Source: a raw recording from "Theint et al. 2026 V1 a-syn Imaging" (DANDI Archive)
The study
The authors inject primary visual cortex (V1) of Thy1-jRGECO1a mice with alpha-synuclein pre-formed fibrils, which seed aggregates like those of Lewy body dementias, or with a control solution. They image the awake mice through a cranial window over the following months to ask how the pathology affects spontaneous and visually evoked neuronal activity.

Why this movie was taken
It is one of many recordings made to compare activity between treatments, times and viewing conditions, and was not chosen for what it shows. The mouse is awake, head-fixed, facing a black screen, 1 month after injection; the file does not say which injection. Two-photon imaging of upper-layer V1; jRGECO1a brightens in neurons and their processes when they fire and does not report aggregates. Left: fluorescence, fixed contrast. Right: dF/F of the same field against each pixel's 30th percentile, 0% black to +60% white; faint flickering grain is photon noise. Pixels 1.1 µm. A 59.6 s excerpt, 150 frames about 0.4 s apart, each averaging 4 raw frames taken at 10 Hz, so brief events are blurred. Frames are rigidly aligned; motion in depth remains and bleaching is not corrected. No stimulus times.

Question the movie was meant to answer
What spontaneous activity, if any, occurs in this field, where and when?

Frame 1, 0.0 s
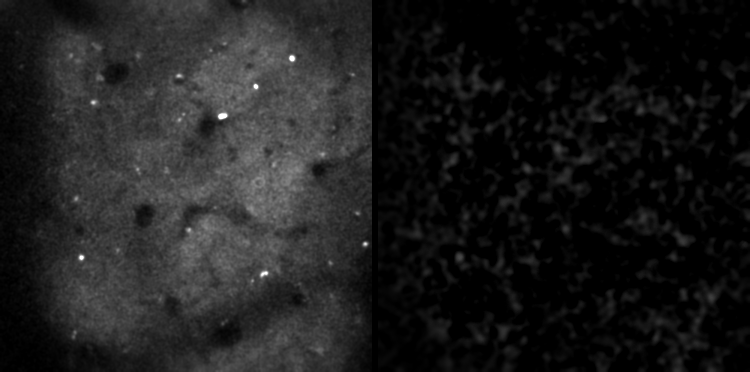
The field is a sheet of upper-layer V1 in an awake mouse, made up mostly of neuropil, the dense felt of dendrites, axons and synapses. In Thy1 lines the sensor is expressed mainly in excitatory pyramidal neurons, so the diffuse glow probably comes largely from their dendrites and axons, blended below resolution. Sharply outlined cell bodies are scarce, which suggests a plane in or near layer 1. Blood vessels carry no sensor and cross the neuropil as dark spots and bands.

When a neuron fires, calcium enters through voltage-gated channels and jRGECO1a brightens. After firing stops the signal falls quickly, with a half-decay of 110 to 180 ms in V1 of anesthetized Thy1-jRGECO1a mice [PMC6181368], so a signal lasting several frames implies continued firing. Even facing a black screen, awake V1 is normally active, driven by recurrent and long-range input and by arousal. The recording asks whether that activity appears here, and the study asks whether alpha-synuclein pathology alters it; this mouse's treatment is unknown.

At this moment the tissue is near baseline: dF/F shows only weak grain, with no soma, process or patch of neuropil clearly rising above it. The compact bright puncta have no matching dF/F signal, so they are not firing now. They may be unresponsive sensor accumulated in lysosomes, as reported for jRGECO1a [PMC4846379], or autofluorescent lipofuscin, and cannot be read as synuclein aggregates.

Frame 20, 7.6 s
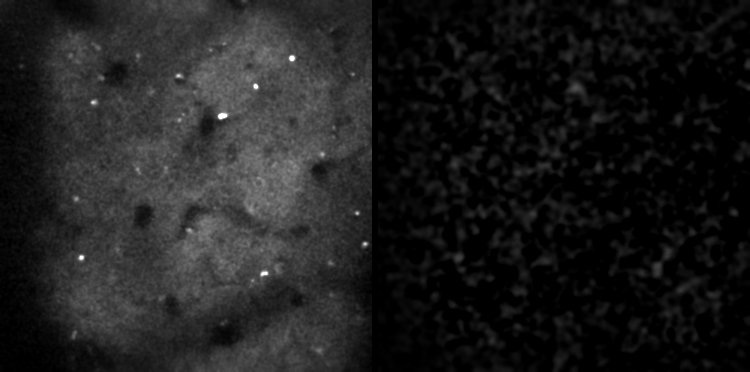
The neuropil stays near baseline for most of these 7.6 s, with one brief exception. At 4.8 s it brightens by about 6% for a single frame, strongest on the right, while the tissue shows almost no displacement. A weak, shared volley of input to many dendrites and axons could produce this and clear within 0.4 s, given how fast jRGECO1a decays in these mice. A rise this small and short could also be a fluctuation in overall brightness, so it remains a candidate.

A small profile beside the bright lower punctum brightens by roughly 20% at 7.2 s and is weaker at 7.6 s. It may be a few spikes in one cell, but the signal is too faint to call from these frames alone. The faint streak in the upper right corner at 7.6 s is just as ambiguous.

The quiet does not mean the neurons are silent. Single spikes in thin processes, or sparse firing that is not synchronized, would probably be lost in the blended neuropil signal and the frame averaging. It does show that no large synchronous activation has crossed this plane so far.

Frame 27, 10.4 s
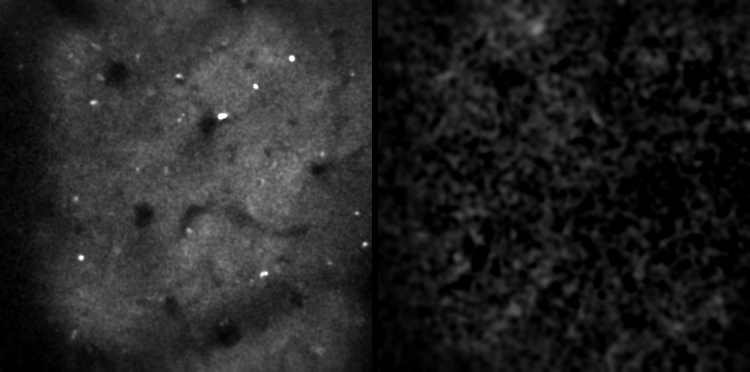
The neuropil may be starting a broad calcium rise. Between 8.4 and 8.8 s the tissue drops to its quietest so far, about 4% below baseline. dF/F then recovers by 10.0 s, more on the right side of the field, and at 10.4 s a diffuse brightening of about 4% spreads through the upper and left neuropil. It is strongest in a small patch near the top edge, faintly present one frame earlier.

A shared rise would fit many dendrites and axons receiving input together, perhaps during a change in arousal. The vessels keep their outline and the puncta their overall brightness, so movement does not obviously explain it, although a rise this small is barely outside the ordinary fluctuations. The thin curved dF/F streak borders the brightest punctum, where a slight displacement would produce one, so I would not read that streak as a firing dendrite.

No cell body stands out. If the rise is neuronal, it should grow or decay over the next second while vessels and puncta keep their shape.

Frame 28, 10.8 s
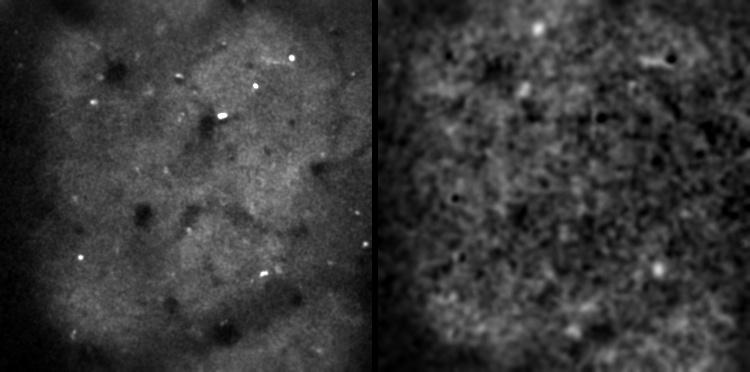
The neuropil brightens across nearly the whole field, from about 4% to 15% above baseline within one frame. Calcium entering many dendrites and axons together is the better explanation. The bright puncta, probably sensor that no longer responds, do not rise with it: their total brightness changes by only about 5%, downward. Most look dark in dF/F partly because their surroundings have brightened. The central vessel also keeps its outline. In V1 of other mice, neuropil fluctuations are coherent over at least 200 µm [PMC5519560], so a rise this broad is plausible.

The tissue has nevertheless moved slightly, by about half a micrometre sideways. A few puncta truly dim, and a short process comes into view beside the upper right punctum, which could be a dendrite firing or one entering the plane. Some of the rise may therefore come from movement in depth. The two may be linked, since running or grooming moves the brain and raises arousal.

Three compact profiles brighten well above the neuropil: one near the top edge, one beside the bright lower punctum and one near the large vessel. They probably fire within the same shared episode.

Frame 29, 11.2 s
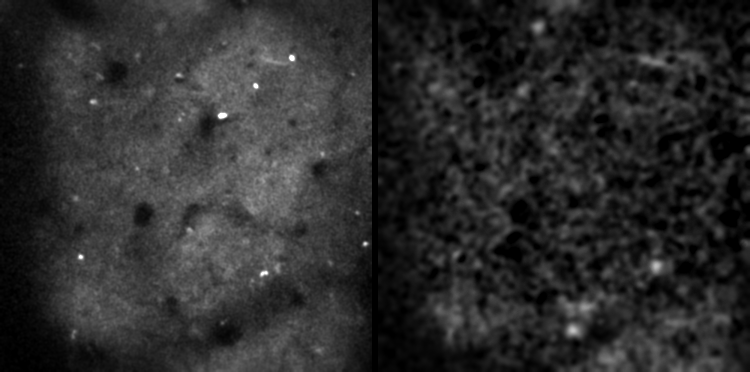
The field-wide neuropil calcium is already falling, from about 15% to 9% above baseline in one frame. This is no faster than calcium clearance allows: jRGECO1a halves in 110 to 180 ms in V1 of anesthetized Thy1 mice [PMC6181368], so a drop of less than half in 0.4 s fits input that is tapering off. The slight displacement of the tissue persists as the signal falls, so a plane returning to its former depth explains the decline poorly. A small contribution from movement still cannot be excluded.

Several local signals outlast the peak. The spot near the top edge dims but remains, so it has risen and begun to fall within about a second, as a calcium transient in a small soma or dendrite might. The profiles beside the bright lower punctum and near the large vessel stay clearly above the neuropil, which suggests continued firing. The short process beside the upper right punctum is still present, now thinner, and could be kept in view by the shifted plane.

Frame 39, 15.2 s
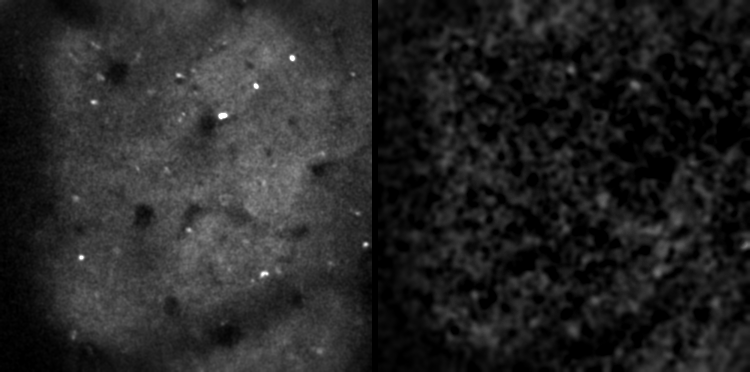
The neuropil carries a second broad calcium rise before it quiets. After falling to about 5% above baseline by 11.6 s, it climbs again across the field to about 12% at 13.6 s. It then declines smoothly, through 9% at 14.4 s, to about 4% at 15.2 s. The puncta keep their overall brightness, within about 6%, so shared input that returns and tapers over nearly two seconds fits better than movement. The tissue is still displaced, by up to 0.9 µm, and rims appear around the brightest punctum, so movement contributes at edges.

Small profiles are active within this episode. The one near the large vessel stays bright from 11.6 to 13.2 s and then fades with the neuropil, as a soma or dendrite firing repeatedly would. A profile beside the right-hand vessel appears at 12.4 s, reaches nearly 40% at 12.8 s and brightens again at 13.6 s. The profile beside the bright lower punctum fades until about 13 s and briefly returns at 14.8 s.

This overlap suggests that local firing and neuropil share a drive, perhaps arousal, though no behaviour was recorded to test that.

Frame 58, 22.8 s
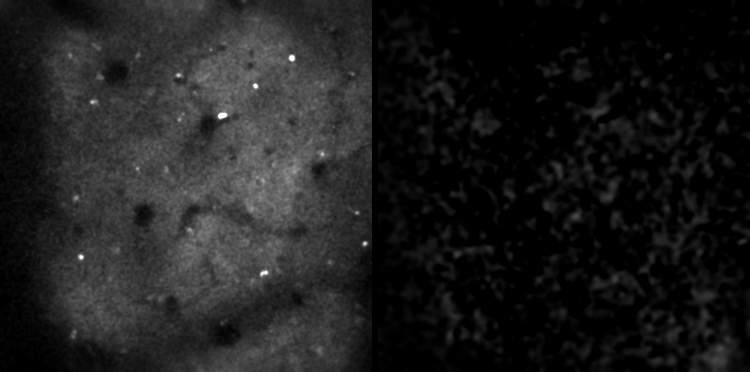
Three small neuronal profiles brighten together at 16.0 s, just after the neuropil has settled: one above the central vessel, one near the right edge and one beside the bright lower punctum. The first two are nearly gone by 16.8 s, as brief bursts would be. Their joint onset without a neuropil rise suggests input shared by a few cells, though one coincidence cannot show it.

The profile beside the lower punctum then gives the clearest firing so far. Its jRGECO1a signal is faint at 16.8 s, strong at 18.4 s, at the 60% dF/F ceiling from 18.8 to 19.6 s, about half that at 20.4 s and gone by 21.6 s. The sensor clears within a few tenths of a second, so this rise and fall over four seconds probably follows a train of spikes that builds and then stops. In raw fluorescence the profile is a ring about 9 µm across with a darker centre, as a small soma with a sensor-poor nucleus would be.

The neuropil rises by only about 5% at 19.2 s, so this is mainly one cell firing. The profile near the large vessel brightens briefly at 20.0 s. By 22.8 s the tissue is near baseline.

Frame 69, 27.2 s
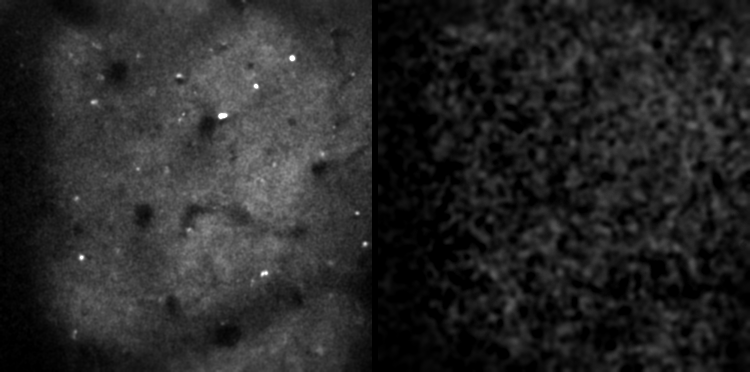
The small soma beside the bright lower punctum fires again. Its jRGECO1a signal stands out at 24.4 s, is still clear at 24.8 s and is gone by 25.6 s, about five seconds after its larger event. It brightens in raw fluorescence too, and holds while the surrounding neuropil darkens from 24.4 to 24.8 s, so a shared brightness change cannot explain it. Recurrence at this site makes intermittent firing by one cell more likely, and this event was probably a shorter or weaker burst.

The profile beside the right-hand vessel also fires again. It appears at 23.2 s at over 30% dF/F, while the neuropil is still near baseline, halves by 23.6 s and is gone by 24.0 s. That sharp rise and quick fall fits a brief burst.

The neuropil brightens diffusely by about 5% at 23.6 s and 7% at 27.2 s, more on the right, with low levels between. The puncta keep their brightness and the vessels their outline both times, so weak shared input is a reasonable reading, though each rise is only a few percent. The small upper spot at 24.4 to 24.8 s sits on a bright punctum, so displacement probably explains it.

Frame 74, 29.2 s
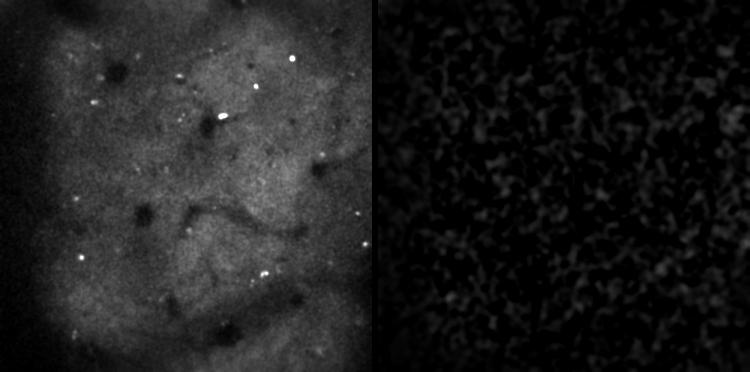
The small neuronal profile just above the central vessel fires: its jRGECO1a signal appears at 28.0 s and stays above 30% through 28.8 s. In raw fluorescence it is a ring about 10 µm across, which suggests a small soma with a sensor-poor nucleus. The profile near the right edge joins at 28.4 and 28.8 s, and the soma beside the bright lower punctum at 28.8 s. These are the same three sites that brightened together at 16.0 s. The repeat makes input shared by a small group of neurons more plausible, although two coincidences can still arise by chance. At 28.4 s a faint oblique line leads toward the right-edge profile, perhaps a process, seen in one frame only.

The neuropil stays about 4 to 5% above baseline from 28.0 to 28.8 s, so any shared drive also reaches the surrounding dendrites and axons weakly.

By 29.2 s all three profiles are back near background together. Such a joint loss within one frame does not require movement, because jRGECO1a in these mice halves in well under 0.4 s. It fits firing that ended in all three cells within the same few hundred milliseconds.

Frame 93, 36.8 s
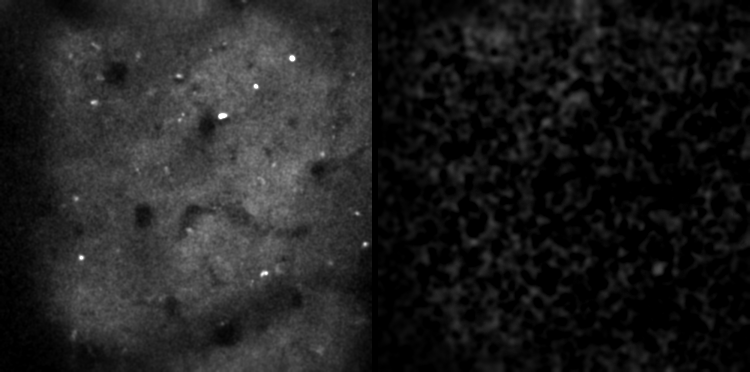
The small soma beside the bright lower punctum fires again and is now the most consistently active site in this field. Its jRGECO1a signal is near background at 29.2 and 29.6 s, climbs by 30.0 s, is strong at 30.4 s, weak at 30.8 s and gone by 31.6 s. The profile stands out in raw fluorescence while the adjacent punctum keeps its shape. Local calcium entry followed by clearance within about a second fits a short burst. A weaker signal at the same site at 36.8 s, about 14%, may be a few more spikes. The intervals between events are too few, and too uneven, to call a rhythm.

The neuropil is quiet through this interval, varying by only 2 or 3% around baseline, so any shared input was small. The faint upper patches at 36.8 s are a similarly small change; the central vessel keeps its outline, so movement is not needed to explain them, but neither are they strong enough to count as an event. Single-frame spots near the upper right edge (31.6 s) and the large vessel (34.4 s) remain uncalled.

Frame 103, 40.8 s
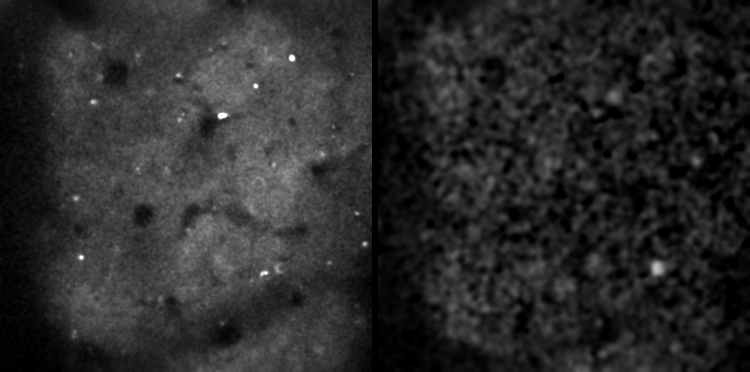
The small soma beside the bright lower punctum fires again. Its jRGECO1a signal is absent at 37.6 and 38.0 s, weak at 38.8 s, about 30% from 39.2 to 40.4 s and rising to 40% at 40.8 s. It holds while the surrounding neuropil changes, so sustained local calcium entry from repeated spikes fits best. Coming about nine seconds after its last clear event, it makes the earlier five-to-six-second spacing look less like a rhythm.

Two neighbouring spots to the upper right of the right-hand vessel appear between 37.6 and 38.0 s, just as most of the neuropil is at its darkest. The upper one lies where the right-edge profile fired before. The lower peaks above 40% at 38.4 s and is still weakly present at 39.2 s. Faint thin processes extend from the pair at 38.0 and 38.4 s, so this may be a small soma firing with its dendrites, or two crossing dendrites.

The neuropil brightens by about 8% at 40.8 s. The puncta keep their overall brightness and the central vessel its outline, so the onset of shared input to many dendrites and axons is more likely than movement.

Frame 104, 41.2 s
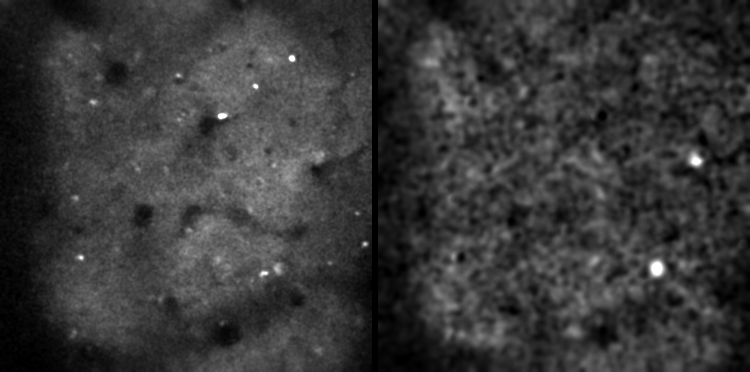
The neuropil reaches about 15% above baseline across the field, roughly twice its level one frame earlier, and two small neuronal profiles fire strongly within this rise. The puncta do not brighten with it (their total falls about 7%) and the central vessel is unchanged, so shared calcium entry in many dendrites and axons explains most of it. A displacement of about half a micrometre may add a little.

The soma beside the bright lower punctum strengthens until its jRGECO1a signal reaches the 60% dF/F ceiling, and in raw fluorescence it changes from a crescent to a filled, rounded profile. Calcium is still building about two seconds after its clear onset, so spikes probably keep arriving, and faster than before. The second profile, beside the right-hand vessel, goes from a faint spot to near the ceiling in one frame and also brightens in raw fluorescence. It is the site that fired at 12.8 and 23.2 s and lies about 20 µm from the 38.0 s pair, so it is probably a different structure.

A weaker spot near the large vessel also rises. Joint firing at sites that were active together near 11 to 14 s suggests shared input or arousal. Faint curved streaks may be dendrites filling with calcium.

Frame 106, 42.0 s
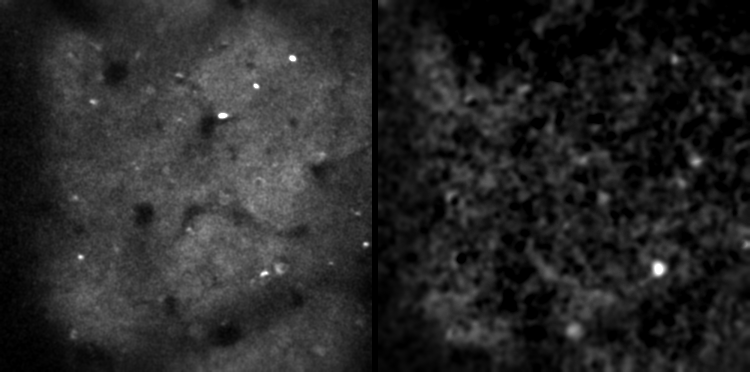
The small soma beside the bright lower punctum keeps its calcium high. Its jRGECO1a signal stays at the 60% dF/F ceiling through 42.0 s, nearly three seconds after onset, while the surrounding neuropil darkens. Continued spiking must sustain it, because the sensor would otherwise clear within a few tenths of a second, although clipping hides any change in rate. In raw fluorescence it now looks like a rim around a darker centre, as a small soma with a sensor-poor nucleus would.

The profile beside the right-hand vessel behaves differently, falling to about 40% at 41.6 s and 30% at 42.0 s. This graded fall in place fits firing that tapers off.

The neuropil declines from about 12% to 6% above baseline. Movement is clearest here: several puncta gain paired dark and bright edges at 41.6 s and their total brightness dips by about a quarter. The neuropil barely drops in that frame, so displacement does not set its brightness, and waning input is the likelier cause of its fall.

A faint curved streak remains in the lower neuropil at 42.0 s and may be a dendrite. The rounded spot near the large vessel holds at about 30%, so firing there is more likely.

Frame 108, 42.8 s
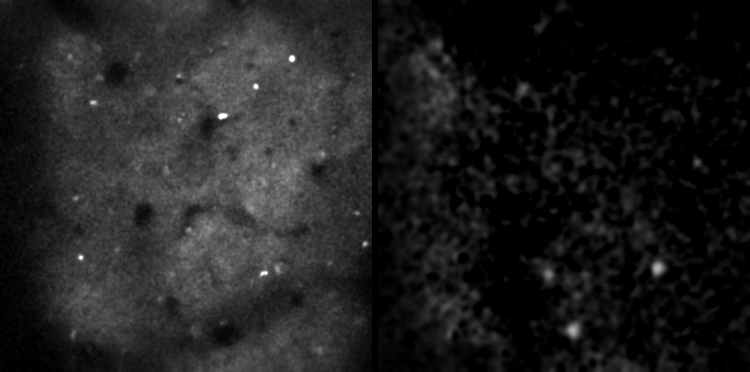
The soma beside the bright lower punctum is now losing calcium. Its jRGECO1a signal falls below the 60% dF/F ceiling by 42.4 s and dims further, to under 40%, by 42.8 s without moving. The decay is slower than the sensor's own, so spiking has probably slowed without stopping. The profile beside the right-hand vessel is almost back to background.

The rounded spot near the large vessel does the opposite, holding and then brightening slightly while the neuropil around it darkens. It has now lasted several frames and is visible in raw fluorescence, so firing in a second small soma or dendrite is more likely.

A third spot, in the lower neuropil, is most distinct at 42.8 s. It lies on the faint curved streak seen at 42.0 s, so this may be one process, with calcium now highest at one place along it.

The neuropil as a whole returns to baseline, within 1% at 42.8 s, while the central vessel keeps its outline. The shared input that began near 40.8 s has therefore probably ended, leaving a few cells still firing.

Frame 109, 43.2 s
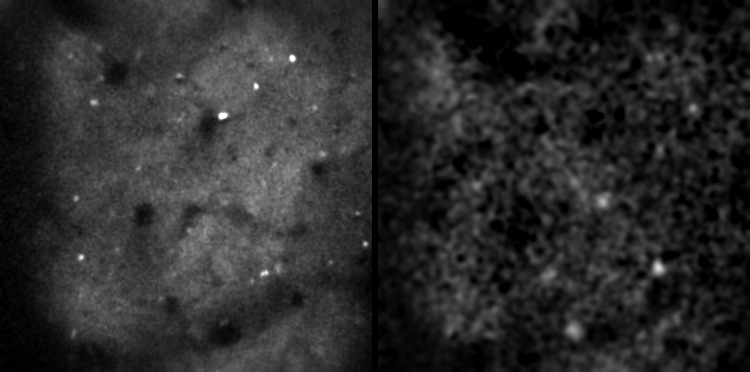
A second broad neuropil rise begins, from baseline to about 8% in one frame, only about two seconds after the peak of the first. The puncta and the central vessel barely change between these two frames, so renewed shared input is more likely than a shift of the plane. As in the 10.8 to 15 s episode, the neuropil is therefore driven in two waves.

The small profile just above the central vessel joins at once. Its jRGECO1a signal rises from background to about 30% where it fired at 28.0 s, with a faint oblique streak leading toward it that could be an attached process. A firing soma is the likely source, though one frame cannot show how long it lasts. A weaker new spot in the upper right stays uncalled.

The soma beside the bright lower punctum stops fading and recovers slightly, to a little over 40%, so it has probably fired again with the neuropil. The spots near the large vessel and in the lower neuropil hold their level. They look less distinct only because the tissue around them has brightened.

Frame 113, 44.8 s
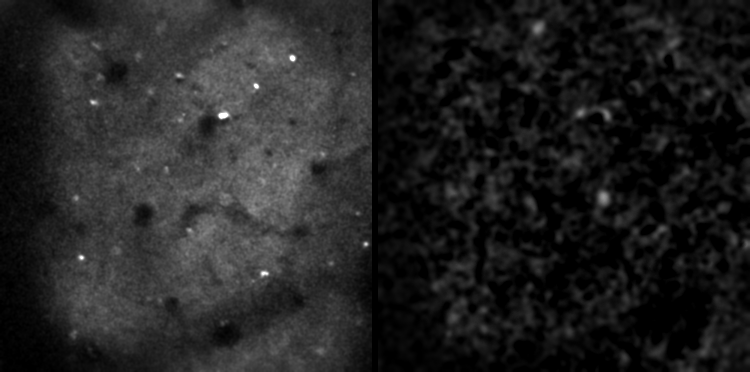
The small soma just above the central vessel is firing. Its jRGECO1a signal nears the 60% dF/F ceiling at 43.6 s, drops by 44.0 s, holds at 30 to 40% through 44.8 s and stays bright as the surrounding neuropil darkens. Clearance alone would have removed the signal by then, so further spikes probably sustain it. In raw fluorescence it is a ring about 10 µm across, as a small soma with a sensor-poor nucleus would be.

The second neuropil wave peaks near 10% at 43.6 s, stays at about 7% until 44.4 s and falls to 3% by 44.8 s, a course of more than a second that fits shared input better than a momentary shift.

Other sites follow it closely. The spot near the large vessel reaches its maximum at 43.6 s and drops by two thirds in the next frame, while the soma beside the lower punctum falls below 20% at 43.6 s and is at background by 44.0 s. Both losses are within the speed of sensor clearance. A spot near the top edge, which also fired at 10.8 s, brightens at 43.6 s, peaks at 44.4 s and is fading at 44.8 s. The curved streak beside the brightest punctum at 44.8 s looks like displacement.

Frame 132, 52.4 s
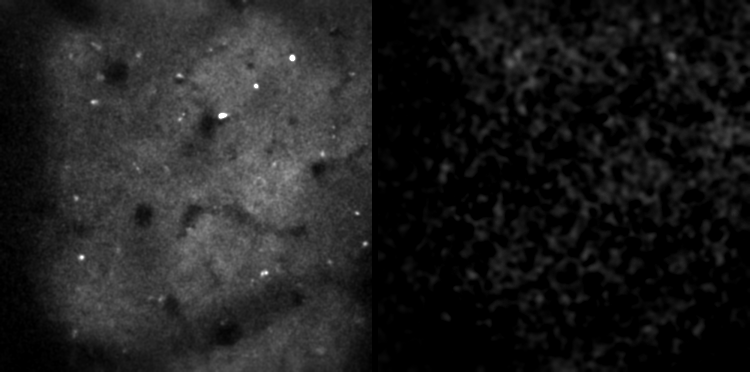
The small soma just above the central vessel keeps firing weakly, then this plane quiets. Its jRGECO1a signal sinks to about 10% by 46.4 s, returns to nearly 30% at 47.2 s and again to about 24% at 48.0 s, and is gone by 49.6 s. Several short bursts of falling strength fit better than one slow decay. A softer spot to its right appears at 46.8 to 47.2 s and returns faintly at 51.2 s, a possible neighbour firing with it.

The soma beside the bright lower punctum fires too, though weakly. It is silent from 44.8 to 48.0 s, appears by 48.8 s, reaches just over 20% at 49.2 s and is gone by 50.0 s. At 49.2 s a short tail extends from it, perhaps a process, and the event ends a pause of about four seconds.

A spot near the bottom edge, just below the large vessel, peaks in the same frame, at about 30%. It is faint from 47.2 s and again at 50.0 to 51.2 s, so this site probably fires intermittently.

The neuropil stays within about 3% of baseline, so firing is again sparse and local, without the broad drive of the previous episode.

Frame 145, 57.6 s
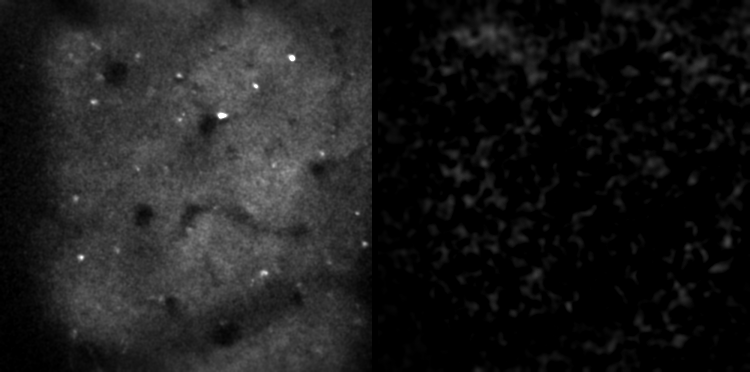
The soma beside the bright lower punctum fires again, only about three seconds after its weak event near 49 s. Its jRGECO1a signal emerges at 52.8 s, climbs to over 40% at 53.6 s, dips at 54.0 s, recovers at 54.4 s and falls below 10% by 55.2 s, with a last faint return at 55.6 to 56.0 s. The dip and recovery suggest two or three short bursts in succession. The neuropil around it darkens between 53.6 and 54.0 s while the profile stays bright, so local calcium entry fits best. The activity is weaker and shorter than the run from about 39 to 43 s. The site has therefore stayed intermittently active to near the end of the excerpt, at irregular intervals.

A spot above it at 53.6 s, present in one strong frame, lies on a punctum and stays uncalled. The upper right spot at 54.0 s also lies on a bright punctum, where displacement is the likelier cause.

The neuropil fluctuates within about 3% of baseline, including the small rise at 56.0 s and the faint patch near the top edge at 57.6 s. No field-wide event is evident in this interval.

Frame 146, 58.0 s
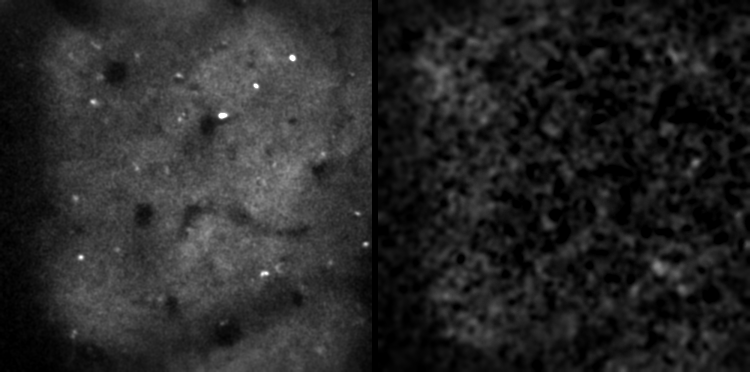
The neuropil brightens by about 6% across nearly the whole field within one frame, most in the upper left, where the patch near the top edge at 57.6 s had been more confined. Arousal-linked input to many dendrites and axons could produce such a rise. The fine structure of the tissue also changes abruptly in this frame, so the plane has probably shifted. Because the rise is weak, the two explanations cannot be separated here as well as they can in the stronger rises near 10.8 and 41.2 s.

The soma beside the bright lower punctum stands out above this background, at about 25%, and is visible as a rounded outline in raw fluorescence. It may be starting another burst, about two seconds after its last faint activity, but its signal is well below its earlier peaks, so it needs to persist. The spot beside the right-hand vessel also brightens, at a site that fired before together with the lower soma, although it lies next to a punctum.

